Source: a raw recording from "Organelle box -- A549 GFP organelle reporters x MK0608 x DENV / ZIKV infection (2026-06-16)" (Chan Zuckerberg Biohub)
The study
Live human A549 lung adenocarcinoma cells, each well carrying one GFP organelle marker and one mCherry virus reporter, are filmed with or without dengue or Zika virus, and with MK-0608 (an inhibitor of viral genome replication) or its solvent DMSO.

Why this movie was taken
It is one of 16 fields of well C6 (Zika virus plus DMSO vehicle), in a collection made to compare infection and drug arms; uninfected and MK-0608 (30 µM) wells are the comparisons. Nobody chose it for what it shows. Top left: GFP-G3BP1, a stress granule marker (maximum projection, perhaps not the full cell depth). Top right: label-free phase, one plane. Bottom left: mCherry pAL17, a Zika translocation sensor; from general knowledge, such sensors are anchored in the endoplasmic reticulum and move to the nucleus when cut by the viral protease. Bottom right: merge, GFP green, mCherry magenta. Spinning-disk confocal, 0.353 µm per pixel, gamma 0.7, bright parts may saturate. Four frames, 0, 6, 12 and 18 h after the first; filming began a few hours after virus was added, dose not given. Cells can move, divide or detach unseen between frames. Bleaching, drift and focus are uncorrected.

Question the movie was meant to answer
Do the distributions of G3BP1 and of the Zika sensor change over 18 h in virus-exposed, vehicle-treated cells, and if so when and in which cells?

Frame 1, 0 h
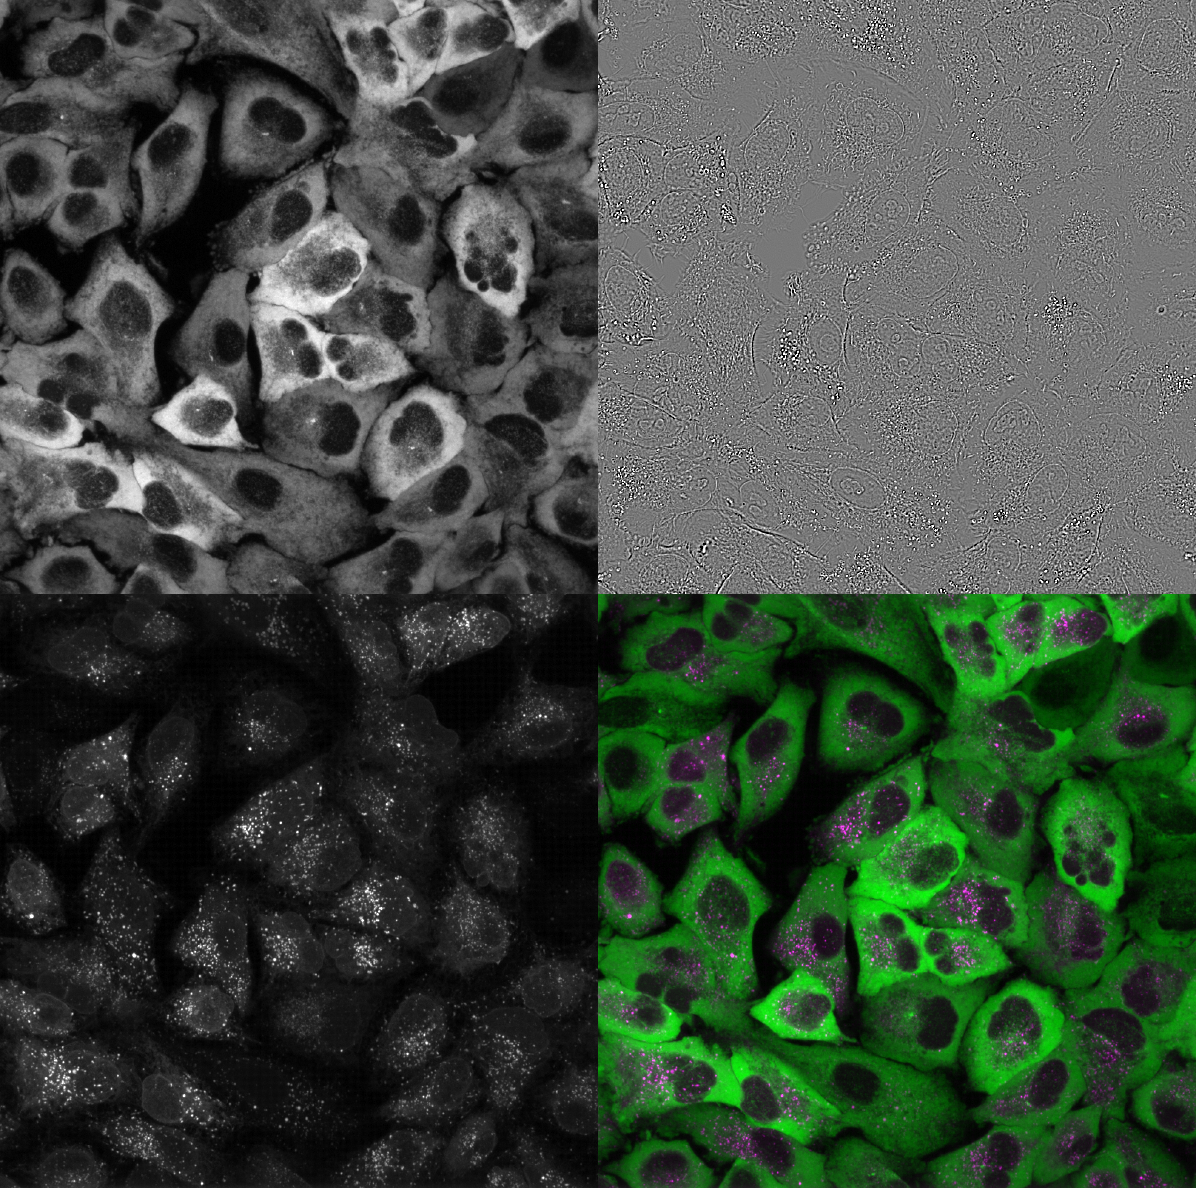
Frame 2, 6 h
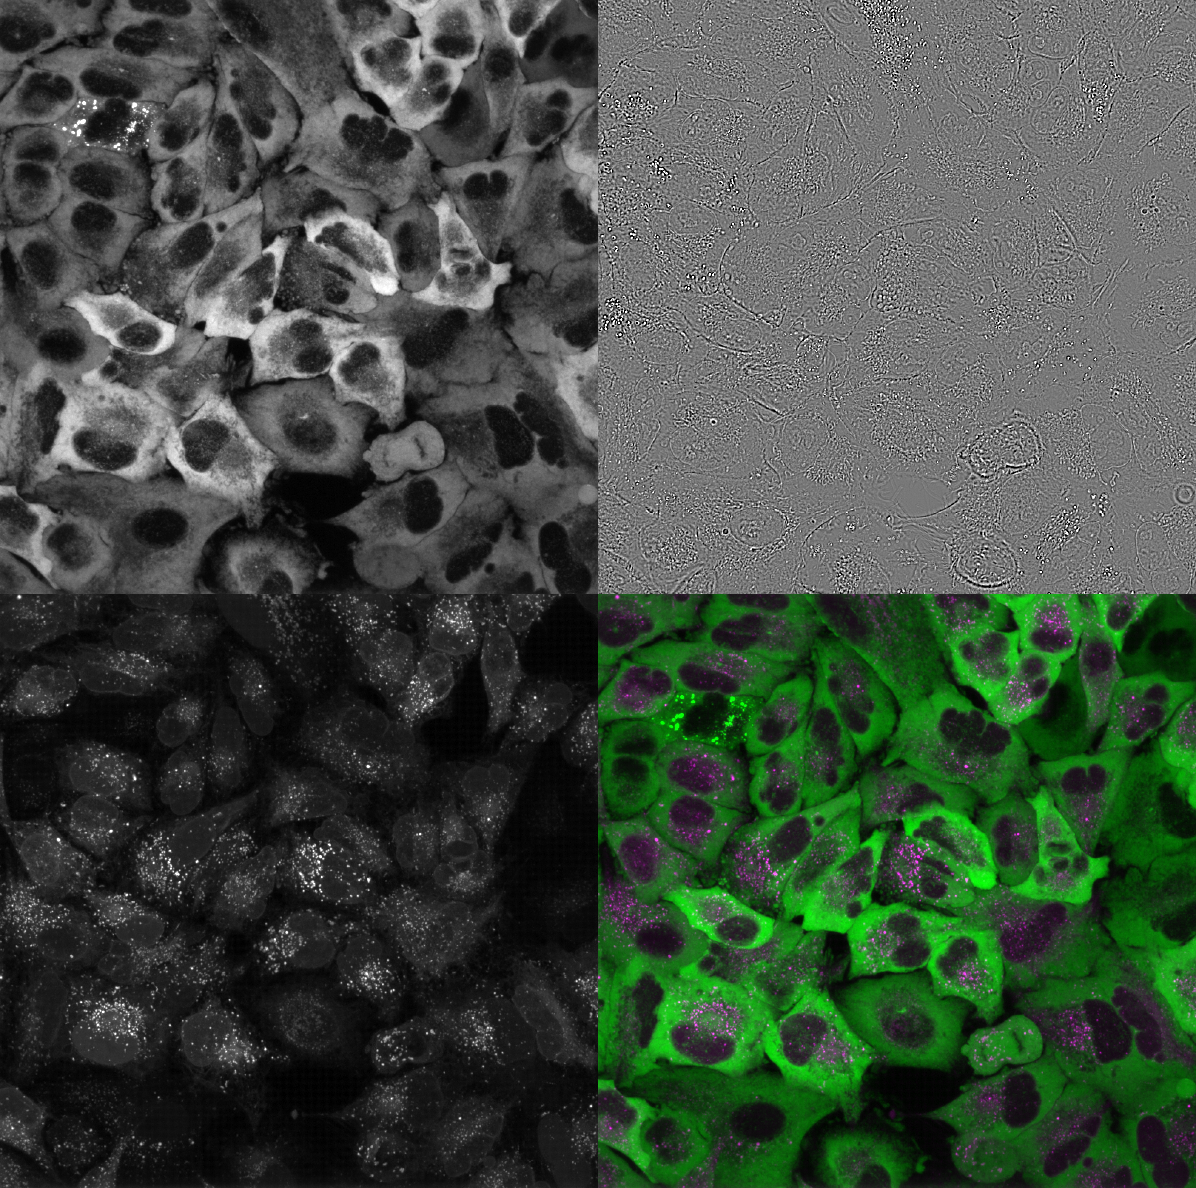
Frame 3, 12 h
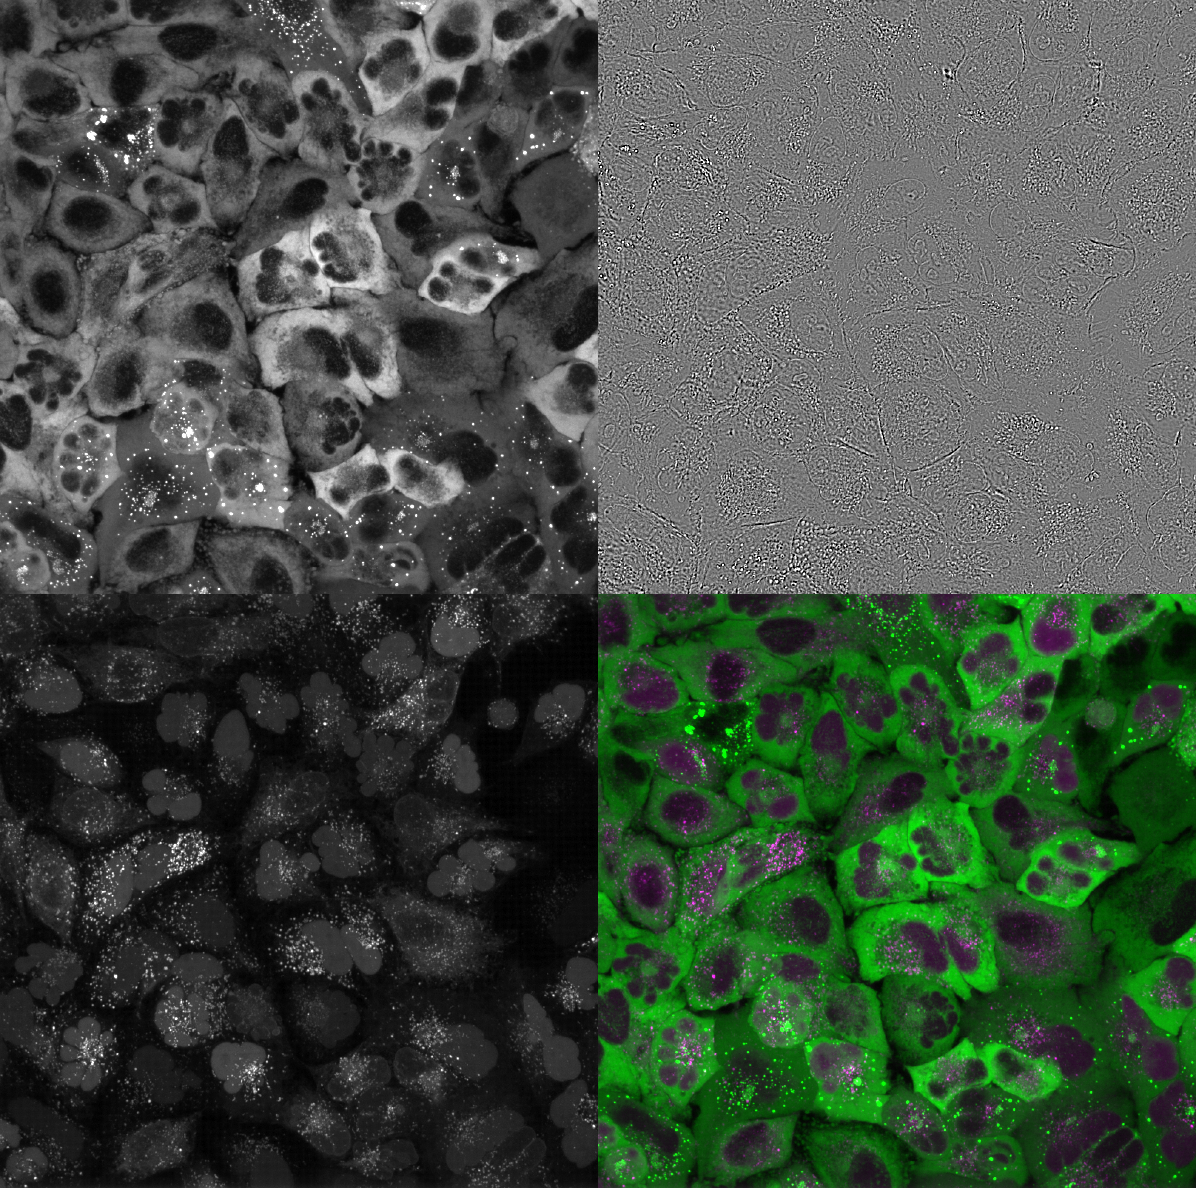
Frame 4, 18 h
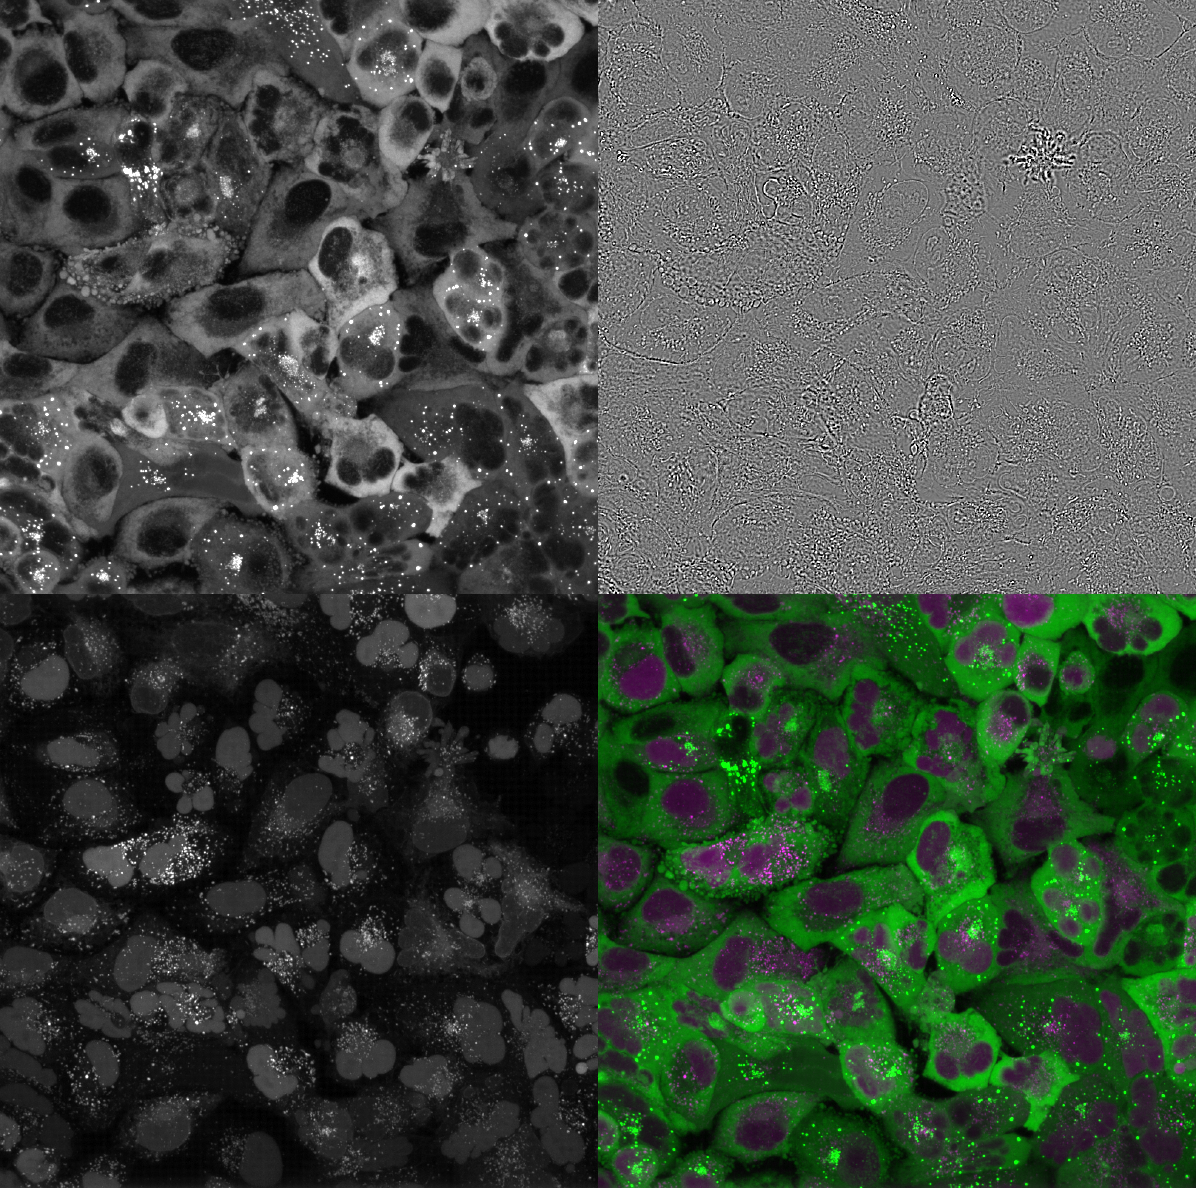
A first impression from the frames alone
Two forms of G3BP1 condensate coexist in one cell: a juxtanuclear cluster and dispersed round granules. Many granule-positive cells hold a tight irregular cluster beside or between nuclear lobes together with separate round granules spread to the periphery. More cells show compact clusters at 18 h. The forms could be two assemblies (stress granules, RNase L bodies, or G3BP1 near viral factories), or one kind delivered along microtubules to the organising centre. Much G3BP1 remains diffuse, unlike the cell condensed at 6 h.

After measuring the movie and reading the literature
Stress-protein granules crowd beside the nucleus during Zika infection
In Zika-exposed cells from one well, granules of the stress protein G3BP1 appear late, some scattered and some packed in one spot beside the nucleus; whether that spot is where the virus copies itself or just a crowded part of the cell was not tested.

What the compartment is, what the granules contain and whether they are transported were not tested: there is no viral stain, no nocodazole, and frames are 6 h apart.

What is seen is two arrangements of G3BP1 granules in the same Zika-exposed cells: a packed patch beside or between nuclear lobes and round granules towards the edge. A strict count found 0, 0, 10 and 17 packed clusters over the four frames, and 0, 0, 10, 23 and 0, 0, 4, 12 in two other fields of the same well; it found none in 12 frames of two uninfected fields and one Zika plus MK-0608 field. The observation and its rise at 18 h are confirmed in 3 of 3 fields, but of one well. The one cell condensed at 6 h looks different.

Statistics per cell are less kind. Of 37 outlined cell-frames, picked partly because a cluster was visible, 28 were packed beyond a uniform null (25/29 at 18 h, 3/8 at 12 h) and 26 also had distant granules. With nuclear area excluded only 15 passed, 13 with distant granules. In a split-half test granules were 2.5-fold enriched in the central 3.5 µm, over 2-fold in 23/37. Core and outer granules could not be separated by size or brightness, as peaks saturate and overlap. Two places are shown; two kinds are not. Projection cannot explain the absence from controls, but it adds thickness and overlap near the nucleus and can exaggerate tightness.

The cluster lies close to the centroid of the cell's mCherry puncta (median 2.9 µm), without granule-by-granule overlap. Those puncta have nearly the same gradient, which speaks for ordinary crowding. For a viral site: smooth G3BP1-bright patches in some infected cells without granules (by eye), and 0 of about 5 granule-bearing MK-0608 cells with a cluster although a puncta zone is visible. Those cells may only be early, and 12 h clusters are themselves often weak.

In print, G3BP1 colocalises with Zika dsRNA (PMC6613768), and Zika gathers membranes and dsRNA in perinuclear compartments of 50-300 µm2 (PMC10754076). Against this, in RNase L-knockout A549 G3BP1 is not enriched in replication organelles (PMC10830107). Small round granules fit RNase L bodies by shape only. In what I could read, the packed and dispersed granules together during live Zika infection were not described; that is all that is left as new.

I put one granule type partly gathered at a probably viral compartment at 45%, plain crowding 35%, two compositions 15%, artefact 5%. This is a modest new case of a known kind.

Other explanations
1. Ordinary juxtanuclear crowding or gathering at the microtubule centre. About 35%. For: sensor puncta fall off almost as granules do (2.1, 1.5, 0.8, 0.5 against 2.5, 1.3, 0.8, 0.7); thicker cytoplasm raises counts in a projection; the nucleus-excluding null was not beaten in 22/37. Against: the densest spot held a larger share of granules than of puncta in 28/37 (modest, 0.29 vs 0.24; puncta detection may lose crowded puncta); 0 of about 5 MK-0608 granule cells has a cluster. Transport cannot be seen at 6 h spacing.

2. Two compositionally different assemblies. About 15%. For: finely packed texture in some clusters; smooth patches without granules. Against: no clean size or brightness split; stress granules and RNase L bodies are described as generally mutually exclusive in a cell. Composition untested.

3. Artefact as the whole cause (projection overlap, saturation, bleed-through, GFP-G3BP1 overexpression). About 5%. Against: same display and projection give no clusters in control frames; no overlap with mCherry above a shifted control. Projection and saturation can still exaggerate how tight and bright clusters look.

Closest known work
Nearest: PMC6613768 (opened, passages). In Zika-infected cells G3BP1 strongly colocalises with dsRNA, partly with NS5, and is found in replication complexes. Same: G3BP1 at replication sites. Left as new here: live appearance of a packed juxtanuclear granule set together with dispersed granules; the site's identity is not shown here.

PMC10830107 (opened): RNase L-knockout A549; 10% of Zika-infected cells have stress granules at 24 h, viral RNA depleted from them, G3BP1 not enriched in replication organelles; wild-type A549 make RNase L bodies after dsRNA. Contradicts a G3BP1-rich factory; different genotype.

PMC7008361 (opened, passages): RNase L bodies are small, spherical, liquid-like, distinct from stress granules; dsRNA, not Zika, in the passages read.

PMC5531678 (opened, passages): TIAR gathers in perinuclear foci with Zika RNA and NS1 in Vero cells, without stress granules; it cites JEV capsid-Caprin-1 sequestering G3BP1 perinuclearly.

PMC10754076 (opened, passages): live imaging of perinuclear Zika main replication compartments, converging independently of microtubules; no G3BP1 in passages read.

PMC11962251 (review, opened, passages): flavivirus use of G3BP1 and Caprin-1, and RNase L bodies.

PMC13426940 (opened, passages): adenovirus mutants give stress granules or RNase L-like bodies depending on mutant; no coexistence in passages read.

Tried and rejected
First spot detectors counted cytoplasmic texture (about 250-440 'spots' in uninfected fields); only strict cluster counts and hand-outlined cells are used. The a check detector also had texture and a higher random-cluster rate. Half-maximum size could not separate the forms (texture, merging, saturation). Profiles centred on the densest point are biased by selection and were replaced by a split-half test. The nuclear-distance measure failed (all near zero, mask caught sensor puncta). GFP between granules is too close to 1 to show a G3BP1-rich matrix. The smooth patch was not quantified or compared with uninfected cells. Bleed-through was tested and not found. Stage-matched MK-0608 cells and other D6 fields could not be tested: the opening limit was used.

